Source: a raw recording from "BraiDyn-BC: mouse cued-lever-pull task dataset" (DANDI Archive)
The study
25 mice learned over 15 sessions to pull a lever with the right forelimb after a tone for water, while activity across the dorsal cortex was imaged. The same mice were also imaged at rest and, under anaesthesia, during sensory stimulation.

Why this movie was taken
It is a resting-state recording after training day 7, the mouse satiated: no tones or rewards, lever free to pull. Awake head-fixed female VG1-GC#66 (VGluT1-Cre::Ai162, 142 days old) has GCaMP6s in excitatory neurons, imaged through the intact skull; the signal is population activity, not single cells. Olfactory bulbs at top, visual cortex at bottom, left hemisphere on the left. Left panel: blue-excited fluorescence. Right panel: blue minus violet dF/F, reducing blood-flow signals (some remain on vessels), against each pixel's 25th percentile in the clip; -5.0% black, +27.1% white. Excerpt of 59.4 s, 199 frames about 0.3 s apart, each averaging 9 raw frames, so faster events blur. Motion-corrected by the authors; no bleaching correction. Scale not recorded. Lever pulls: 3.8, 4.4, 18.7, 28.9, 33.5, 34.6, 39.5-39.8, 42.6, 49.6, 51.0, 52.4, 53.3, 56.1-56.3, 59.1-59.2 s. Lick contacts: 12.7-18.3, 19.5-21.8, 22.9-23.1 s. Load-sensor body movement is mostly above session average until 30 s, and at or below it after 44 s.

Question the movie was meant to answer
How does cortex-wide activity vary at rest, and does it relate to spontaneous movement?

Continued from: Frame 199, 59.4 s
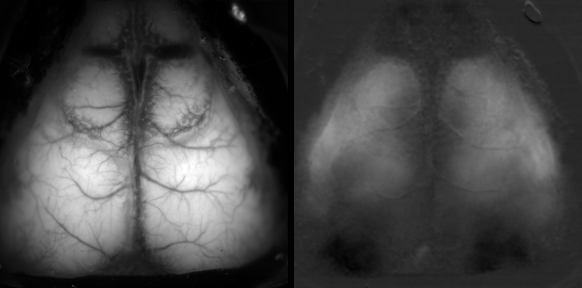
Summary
Excitatory neurons across the dorsal cortex work as interconnected areas, recruited globally or in subsets by thalamic, callosal and neuromodulatory inputs; GCaMP6s reports their pooled calcium. Early on, largely bilateral activations recruited somatosensory, visual and, more weakly, frontal cortex (peaks near 1.5-1.8, 4.2-4.8 and 12.9 s), then collapsed within about a second or narrowed. During licking (12.7-23.1 s), frontolateral and lateral cortex stayed active while medial, probably limb or trunk, patches faded. From 30 s, areas separated more: a left-sided sensorimotor response followed the 33.5 s pull, visual cortex rose abruptly at 39.3 s, somatosensory areas followed around the 39.5-39.8 s pull, and visual cortex rebounded almost alone at 41.1-41.4 s. After a shared trough at 44.1 s, weaker regional patterns alternated, including paired frontal activation at 47.1 s. Visual-retrosplenial-medial frontal activation then appeared at 54.0, 55.2-55.5 (with frontal cortex) and 58.2 s, separated by troughs (54.9, 57.3 s). At 59.1-59.4 s, frontal and somatosensory cortex activated with a pull while posterior visual foci stayed low.

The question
The movie answers the first half clearly: resting activity varies strongly, from near-global recruitment (12.9 s) through regional patterns (39.3, 59.4 s) to shared troughs (54.9 s). On the second half it shows a clear but incomplete relation. In 2 s bins, mean cortical signal follows load-sensor body movement (r = 0.76; at most 0.41 when the traces are shifted against each other), and still does without the licking period (r = 0.70). In two other resting mice the same comparison gave 0.68 and 0.18, so it is not universal. Movement is not sufficient to explain everything: the second-largest cortex-wide peak, at 55.5 s, came with movement at half its average. Pulls predict less: some accompany somatosensory activation (4.2, 34.2, 42.9, 59.4 s), the 28.9 s pull a moderate one, and the 49.6, 52.4 and 56.1-56.3 s pulls little. Coarse movement logs, few events and 0.3 s averaging prevent firm conclusions about cause or order. Blood-flow correction distorts some small frontal and midline dips, but the deep troughs and fast collapses are present in the blue-excited fluorescence itself.

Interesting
1. An abrupt visual activation, often with retrosplenial and medial frontal cortex, recurred at 39.3, 41.1, 54.0, 55.2 and 58.2 s; the last three came within about 4 s while body movement was low. This could be a low-arousal internal rhythm or eye movements. Abnormal synchrony of the kind reported in some GCaMP6 crosses fits less well, because those events were largest in anterolateral cortex and usually weak in visual cortex [PMC5604087]. The repetition is clear; its cause is not. Pupil and eye video, unbinned frames and local field potentials would separate these.

2. Visual cortex showed dim cores inside active rims on both sides at 58.2-58.5 s, then paired dark cores at 58.8-59.4 s; similar paired posterior troughs occurred at 31.5 and 42.3 s. Primary visual cortex may be suppressed, or lose drive faster, while higher visual areas stay active. I am fairly sure of the pattern, which blue-excited fluorescence shares, but not of suppression. Retinotopic mapping and recordings from inhibitory neurons would test it.

3. The right lateral focus that stayed bright during licking may not be a simple lick response. In two task recordings of this mouse, licking raised frontolateral and medial areas but barely this site. Whisking or body movement during the bout could be needed. Face video would test this.

4. The olfactory bulbs usually moved with cortex (r = 0.66) but sometimes opposed it (6.9, 10.8, 38.1, 55.2, 59.1 s). In awake mice, sniff timing predicts much of bulb output [PMC3610170], so sniffing could add a separate drive; I am moderately confident. Simultaneous breathing measurement, and naris occlusion, would test this.

